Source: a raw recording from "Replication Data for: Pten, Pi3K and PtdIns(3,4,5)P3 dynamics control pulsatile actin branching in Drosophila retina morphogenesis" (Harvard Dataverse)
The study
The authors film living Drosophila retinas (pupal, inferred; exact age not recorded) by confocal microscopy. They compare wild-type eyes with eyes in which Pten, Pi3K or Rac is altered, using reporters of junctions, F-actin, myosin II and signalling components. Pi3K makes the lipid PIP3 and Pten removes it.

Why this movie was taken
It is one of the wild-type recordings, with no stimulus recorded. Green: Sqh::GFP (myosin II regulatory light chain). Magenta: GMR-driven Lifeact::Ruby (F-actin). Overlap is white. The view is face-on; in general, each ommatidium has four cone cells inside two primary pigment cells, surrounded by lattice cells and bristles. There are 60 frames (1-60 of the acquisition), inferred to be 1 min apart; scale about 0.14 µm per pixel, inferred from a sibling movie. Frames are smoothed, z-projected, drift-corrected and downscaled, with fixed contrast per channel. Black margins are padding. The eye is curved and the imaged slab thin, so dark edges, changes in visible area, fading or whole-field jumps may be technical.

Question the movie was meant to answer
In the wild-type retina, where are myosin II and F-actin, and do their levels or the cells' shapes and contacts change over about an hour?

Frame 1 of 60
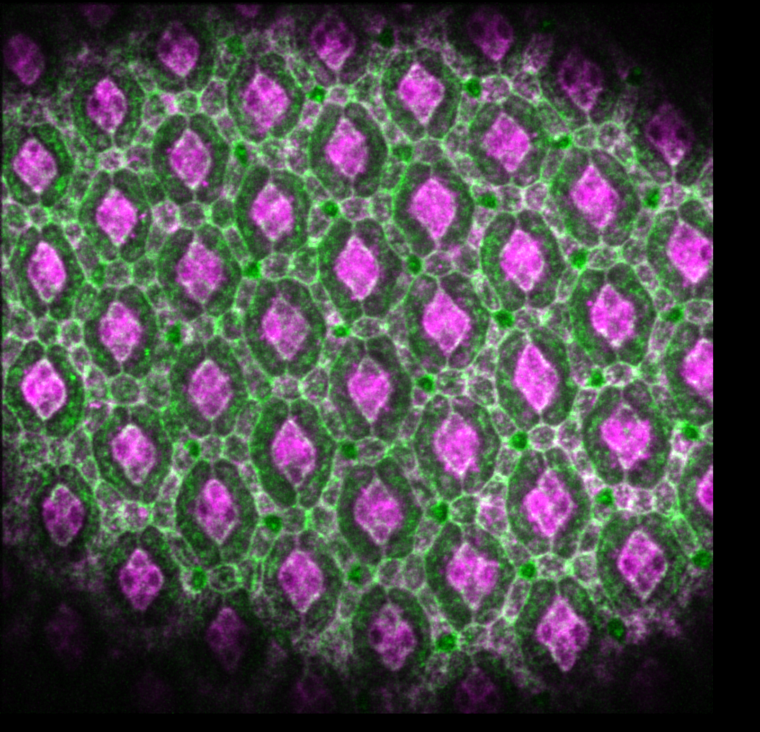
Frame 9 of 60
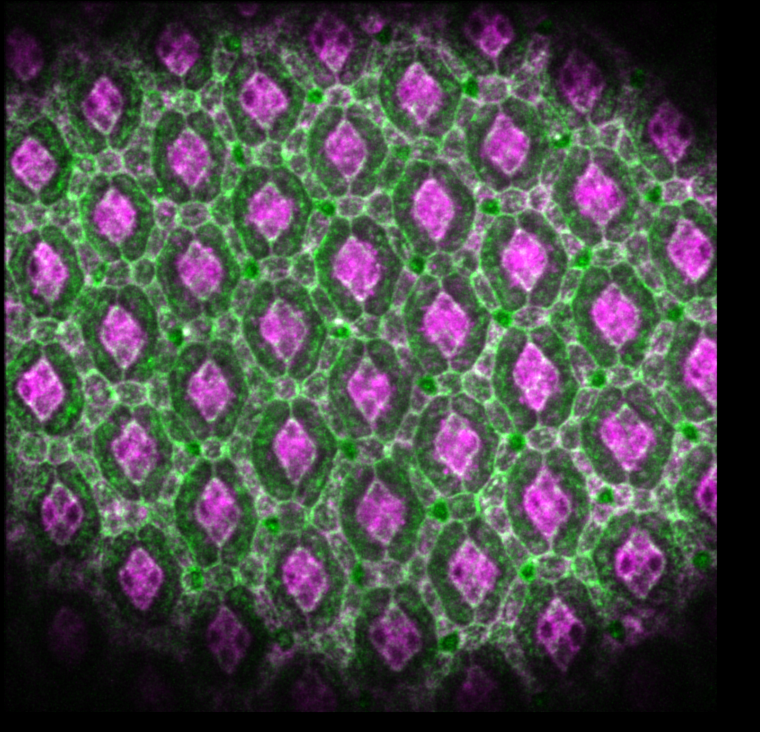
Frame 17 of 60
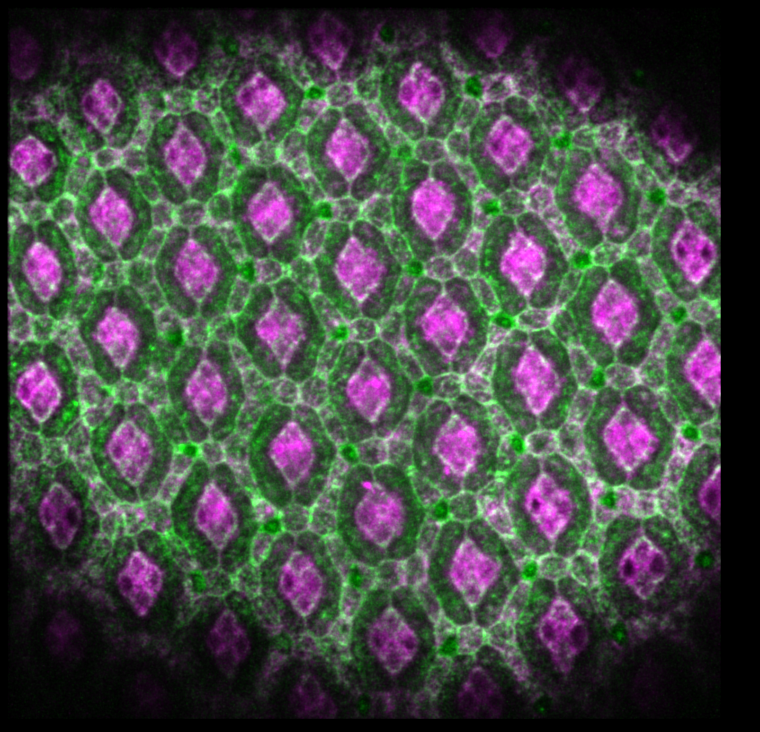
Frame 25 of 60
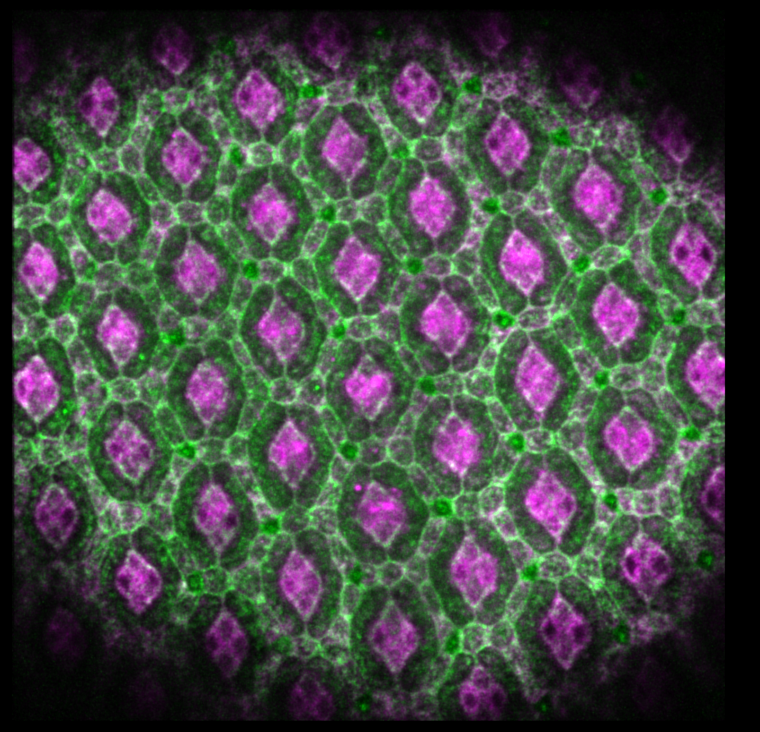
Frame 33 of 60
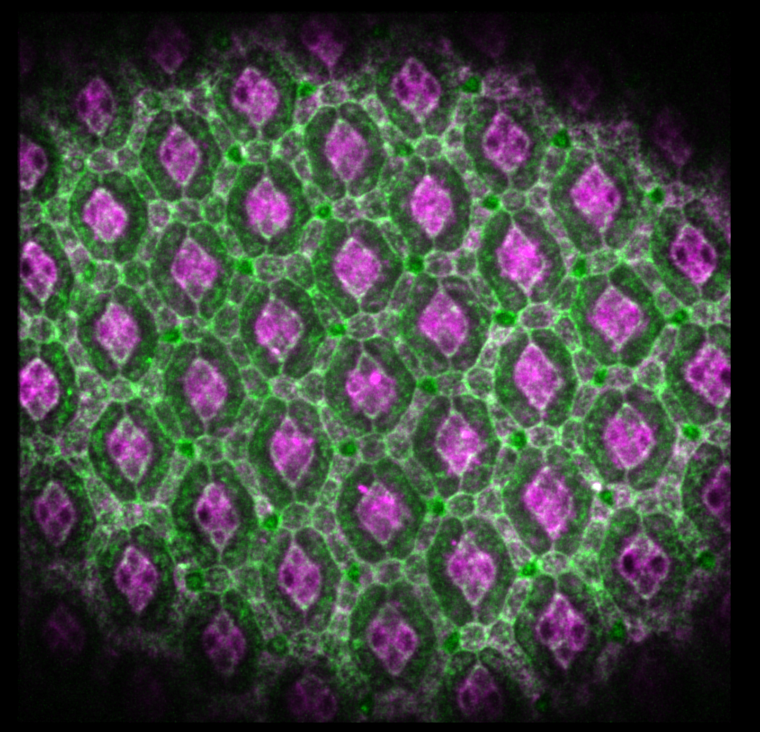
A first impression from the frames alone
Lattice apices condense into an actomyosin focus, hold for about 10-15 frames, then vanish. Seen: small apices shrink to a spot rich in Sqh and Lifeact. The spot lasts from about frame 7 to 16 at the left site, about 2 to 17 above and to the left, and about 29-30 to 40 at the lower right. It then goes within a few frames, and a neighbouring lattice cell abuts the bristle. Known: excess lattice cells are removed by apoptosis in the pupal eye. Inference: the similar dwell times suggest a two-step exit, with constriction first, then a held apical plug released when the neighbours' new junction is complete. Three sites are too few to establish a fixed time.

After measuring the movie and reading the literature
Vanishing eye cells leave a brief actomyosin spot
In two living fly eyes, six small surface cells, at least five of them beside bristles, ended as a bright spot of actin and myosin that lasted roughly 5 to 13 film frames (about a minute each) and then disappeared, much as dying cells leaving other fly tissues are known to do.

What the claim most needs cannot be tested here: no caspase reporter shows death, no depth shows exit, no junction marker shows when neighbours seal the gap, and nothing was perturbed. What follows is a description.

During pupal life the fly retina removes surplus lattice cells by apoptosis (established knowledge). The first reader saw three small apices beside bristles become a spot rich in myosin and F-actin, persist, and vanish. All three are there: about frames 7-13 with a Lifeact-rich remnant to 18, 8-16 and 29-40. A blob detector on both channels recovered them at 2-18, 7-16 and 29-41. When the spot goes both signals fall, though myosin only modestly at the third site. Bleaching is smooth, drift small and saturation rare.

Two more convincing cases lie in the same movie and one in the only other movie with both reporters, six in all from two eyes. In four of the six, a bounded cell is seen shrinking first. Three further candidates are unclear. Myosin-only movies could not decide.

Several measurements go against a tidy story. Dwell, judged by eye, runs from about 5-8 frames to at least 12, so the reader's 10-15 frames is not general. The order in which myosin and F-actin fall differs between sites. There is a one-frame return of signal at one site and a brief return of F-actin at the second-movie site. A strict compactness test gave sustained runs at only three of the six. Smoothing and projection could turn a tiny ring, or an upright actomyosin cable seen end-on, into an apparent plug, and movement in depth could contribute to its loss.

The best reading remains elimination of surplus lattice cells with an actomyosin remnant at the closed apex. The reader's mechanism, a plug released when the neighbours' junction is complete, is untested. Closeness to bristles is suggestive only, because the comparison with random points is crude.

The source paper was not found in the open collection, and its record does not mention cell removal. The nearest paper opened describes dying fly leg cells in which myosin gathers as the apex closes, is kept, and detaches as junctions are internalised (PMC6658619). In the notum, myosin and F-actin rise in the last 10 minutes of extrusion (PMC9233712). What is left as new is a retinal example with approximate durations: real, seen in a second eye, and expected.

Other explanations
1. The cell or its remnant slips below the imaged slab without being eliminated: about 12%. For: thin projected slab, no depth data, brief returns at B and H. Against: single cells vanish while adjacent junctions and the bristle stay visible, and the gap fills.
2. An ordinary actomyosin pulse or neighbour exchange at a bristle contact: about 10% for the convincing sites, likelier for E, F and I. Against: a bounded cell shrinks first (4 of 6) and does not reopen in the frames viewed.
3. A bristle-cell actin structure or debris: about 2%, most open for D, where no shrinking cell was seen. Against: at B, C, G, H the spot comes from a shrinking lattice apex.
4. Drift, saturation or splicing: under 1%.
Within the main explanation, loss of the spot may be internalisation and detachment of junction-linked myosin by the dying cell, as in the leg (PMC6658619), rather than release by neighbours. These data cannot separate them.
Projection and smoothing: they cannot easily create a shrinking cell, but can make a tiny unresolved ring, or an apico-basal actomyosin cable seen end-on, look like one compact plug. The shape of the focus is therefore not established, and its loss could be partly movement in depth.

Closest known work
Nearest: PMC6658619 (opened), apoptotic cells in the Drosophila leg. Same: apical constriction first, myosin accumulates as the apex closes, is kept for a time, then detaches from the apical surface as apoptotic junctions are internalised. Differs: other tissue, apico-basal cable followed in depth, death marked. Left as new: a retinal example in lattice cells, with both reporters and approximate durations.
PMC9233712 (opened): pupal notum. Same: myosin II and F-actin accumulate in the last 10 min of extrusion, in the dying cell and neighbours. Differs: timed up to closure; no retained spot noted in the passages read.
PMC2895643 (opened): pupal-eye patterning with cell death; allows for effects of bristle groups on death. No actomyosin at removal in the passages read.
PMC12848579 (opened): pupal-eye F-actin in support cells; the passages found mention pruning by apoptosis, not the exit.
PMC7132776 (listing only): larval abdominal cells with a pulsatile apical network constrict and die.
PMC1950886 (listing only): genetics of lattice-cell death.

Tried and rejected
A fixed dwell time: contradicted (5-8 to at least 12 frames). Myosin always leaving before F-actin: suggested by A, contradicted by B. Automated contrast-and-area dwell: too noisy, and failed for A, C and H. Most other top blob tracks are cone/primary-cell vertices, not closures. A bristle bias as a discovery: not claimed; A-F lie 4-19 px and H, I 12-19 px from a detected bristle, against 5-14% of random points within 20 px, but the random points were not lattice apices, selection was partly guided, and G was ambiguous (91 px at frame 6, 16 px at frame 31).

